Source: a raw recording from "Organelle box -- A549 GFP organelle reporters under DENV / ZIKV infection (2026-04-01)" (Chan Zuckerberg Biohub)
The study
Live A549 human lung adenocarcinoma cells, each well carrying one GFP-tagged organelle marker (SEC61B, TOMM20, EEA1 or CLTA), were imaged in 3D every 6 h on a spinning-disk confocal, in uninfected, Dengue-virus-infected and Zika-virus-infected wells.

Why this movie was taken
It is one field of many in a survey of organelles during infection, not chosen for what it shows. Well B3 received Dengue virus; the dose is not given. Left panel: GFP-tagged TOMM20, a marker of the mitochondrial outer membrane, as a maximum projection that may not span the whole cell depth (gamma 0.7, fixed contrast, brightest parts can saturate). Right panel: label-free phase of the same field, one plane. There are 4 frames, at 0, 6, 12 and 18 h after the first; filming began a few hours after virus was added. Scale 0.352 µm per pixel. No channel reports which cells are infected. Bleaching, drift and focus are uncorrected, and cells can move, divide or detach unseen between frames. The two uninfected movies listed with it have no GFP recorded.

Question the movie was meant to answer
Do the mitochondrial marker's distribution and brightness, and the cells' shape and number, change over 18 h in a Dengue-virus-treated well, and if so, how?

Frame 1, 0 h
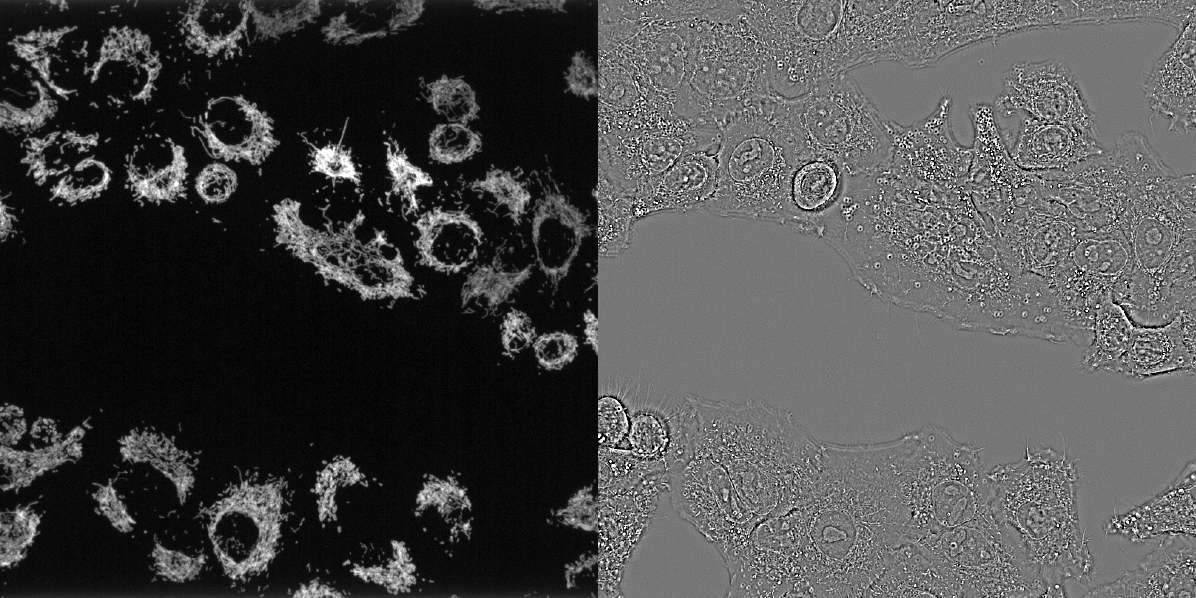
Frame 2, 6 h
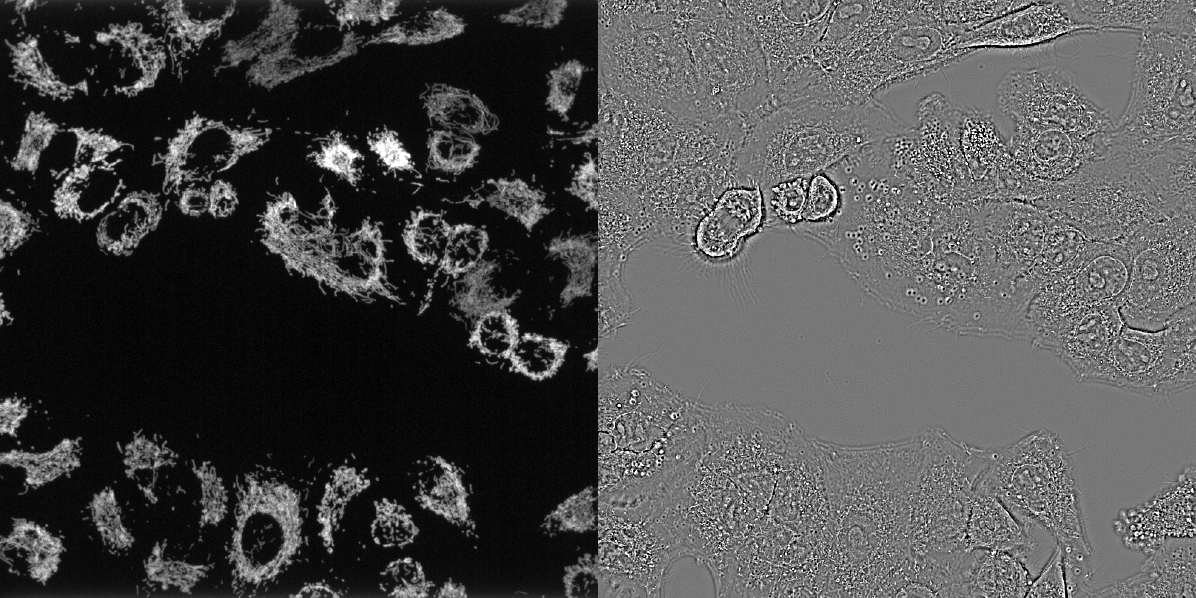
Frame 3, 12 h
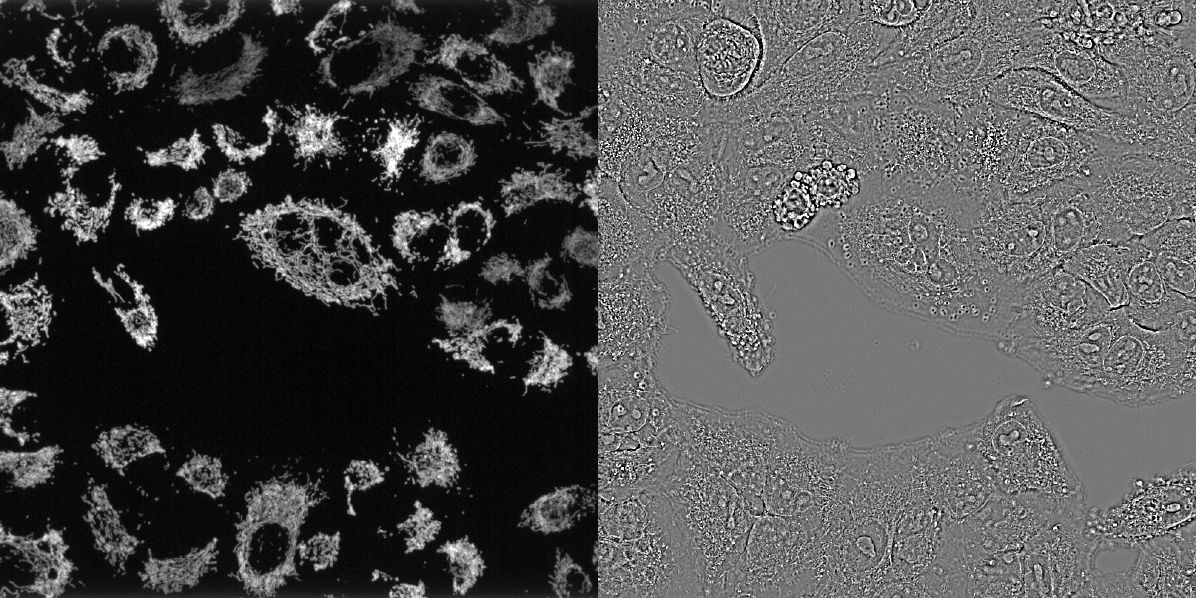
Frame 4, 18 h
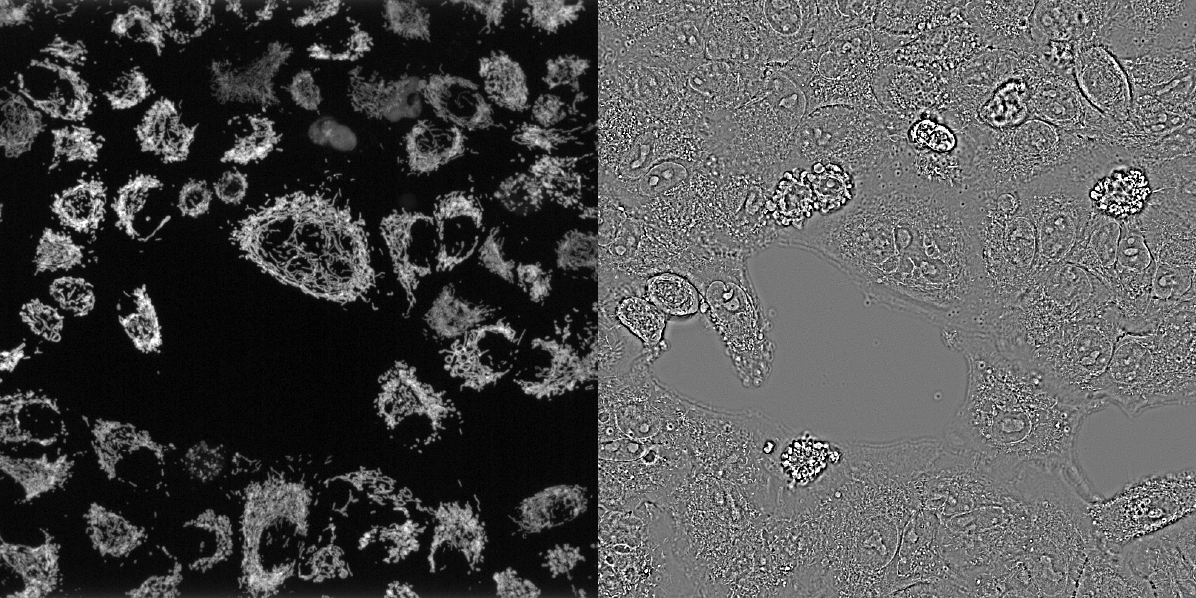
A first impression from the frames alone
Rounded, blebbed pair keeps compact mitochondrial rings for 12 h without respreading or collapsing. The two small cells replace one rounded cell by 6 h, stay almost in place through 18 h, and bleb first in one and then in both, yet each keeps a distinct TOMM20 ring of similar size. Completed apoptosis usually takes hours and disorganises mitochondria, and normal daughters flatten. The adjacent cell that looked in anaphase at 6 h leaves no comparable rounded pair, so the failure is local. Some blebbed debris already lay beside the rounded parent at 0 h, so the trouble may have begun before division. This may be stalled death, persistent actomyosin-driven blebbing with viable mitochondria, or failed adhesion after mitosis. Shared parentage is inferred, and an uninfected field also contained a blebbed pair, so a viral cause is unsupported.

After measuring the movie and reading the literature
Two newborn cells stay round and bubbling
In a dengue-treated dish, two probable sister lung cells stayed small and round for about 12 hours and became covered in surface bubbles, while their mitochondria kept a ring shape; whether they were alive, and whether the virus mattered, was not tested.

First, what could not be tested: viability, caspase activity, adhesion, infection, and whether these are truly sisters. Frames are 6 h apart and no channel reports any of these.

When a cultured cell divides it rounds up, and its daughters normally flatten again (established knowledge). Here, in 1 pair, one smooth round cell at a gap edge is replaced by 6 h by two small touching cells. One blebs at 6 h and both bleb at 12 and 18 h, nearly in place. Each keeps a TOMM20 ring 12-13 µm across with blebs outside it. That part of the first observation stands, with limits: both cells are seen blebbed in only two frames, and the right cell loses 36% of its TOMM20 at 18 h while the field mean barely changes.

Are they dying? Corpses in the same 18 h frame have smooth GFP (texture 0.13-0.21); the pair has 0.31-0.38. Dimming the pair in silico to corpse brightness leaves 0.27-0.34, so brightness is not the reason, but a 2-px blur gives 0.16-0.23, so focus could be part of it. A shrunken cell in another dengue well keeps pair-like texture for 12 h. The marker sits on the outer membrane, so a retained ring does not prove life. Nuclei look intact, by eye.

Could projection or excerpting make this? Roundness and blebs are seen in the separate phase panel, so no for the core; the right cell's dimming and part of the texture contrast, possibly yes. Sampling at 6 h could also hide a respread and re-rounding, or an exchange of cells.

Is it unusual? Beside the pair a cell in anaphase left no round pair at the next frame, and another round pair had gone by 6 h. In the uninfected well, 2 of 2 blebbed pairs were replaced by flat cells by the next frame. A lasting pair was found in 0 of 5 other movies, though single shrunken objects did persist. One pair against two cannot implicate dengue.

I favour daughters that failed to respread and stayed blebbing without collapse (about 50%), with slow death close behind (about 38%). Summed TOMM20 of 443 before and 501 after is compatible with division.

The record reports no result and no paper was found. The nearest paper opened, PMC4444126, shows blebbing at mitotic exit that resolves faster in controls; PMC3142233 shows blebbing death hours after failed cytokinesis. What remains is one unusually long example of a known behaviour.

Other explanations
1) Slow or early-stage death of one or both cells, about 38%. FOR: no respreading; right cell's 36% loss; other blebbed cells at 18 h have dim punctate TOMM20 (means 0.161, 0.093), possibly later stages; the DENV2_1 cell shows that texture does not prove life. AGAINST: intact-looking nuclei, stable ring size, left cell's TOMM20 rises.
2) Different or unrelated cells at the same place, about 10%. FOR: 6 h gaps, mitosis next door, no drift correction. AGAINST: small displacement, similar size, similar nucleolar look at 12 and 18 h.
3) Focus, projection or display artefact for the core observation, about 2%: round shape and blebs appear in the separate phase panel. The right cell's dimming and part of the texture contrast could still come from depth.
4) Dengue as cause (a cross-cutting question): cannot tell. No infection channel; 1 lasting pair here against 2 short ones in a single uninfected well.

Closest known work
Nearest: PMC4444126 (opened at passages). Cells in tumour-treating fields bleb at metaphase exit, with aberrant exit and later apoptosis; sham cells bleb less often and resolve faster. Same: blebbing around division that is usually transient in controls. Differs: other cells and insult, minute-scale blebbing, disordered chromosomes. Left as new: only that 1 probable sister pair stayed round for 12 h with TOMM20 rings kept.
PMC3142233 (opened at passages): HeLa cells bleb and die by caspase-dependent apoptosis about 7-10 h after failed cytokinesis. Same: blebbing hours after division. Differs: drug-treated binucleate cells and frank death; here two separate cells.
PMC10165398 (opened at passages): partial adhesion loss causes actomyosin-dependent rounding of viable cells able to respread. Differs: interphase cells, Accutase, conditions chosen to avoid blebbing.
PMC5180086 (not opened; abstract opening): Zika causes abnormal mitosis and apoptosis in neural progenitors.
PMC3966871 (not opened; abstract opening): proteome of dengue-infected A549, no live shape tracking.

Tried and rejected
Phase correlation for drift gave implausible shifts (73,132 px), so none was applied. Bleaching rejected for the right cell's dimming. Texture as proof of viability rejected: the DENV2_1 shrunken cell scores the same, and a 2-px blur lowers the pair into nearly the corpse range. The phase-contrast scan, first truncated, was rerun in full on the five other movies with a stricter cut. It is not specific for pairs: it flags mitoses, corpses and granular cells, including objects staying at about one site in DENV2_1 (272,375) at 0-6 h and ZIKV1_7 (526,368) at 6-18 h, so pairs were judged by eye on the frame sheets. Not every flagged object was cropped. Three other sites in the main movie were checked: one round pair had gone by 6 h, two were not blebbed pairs.

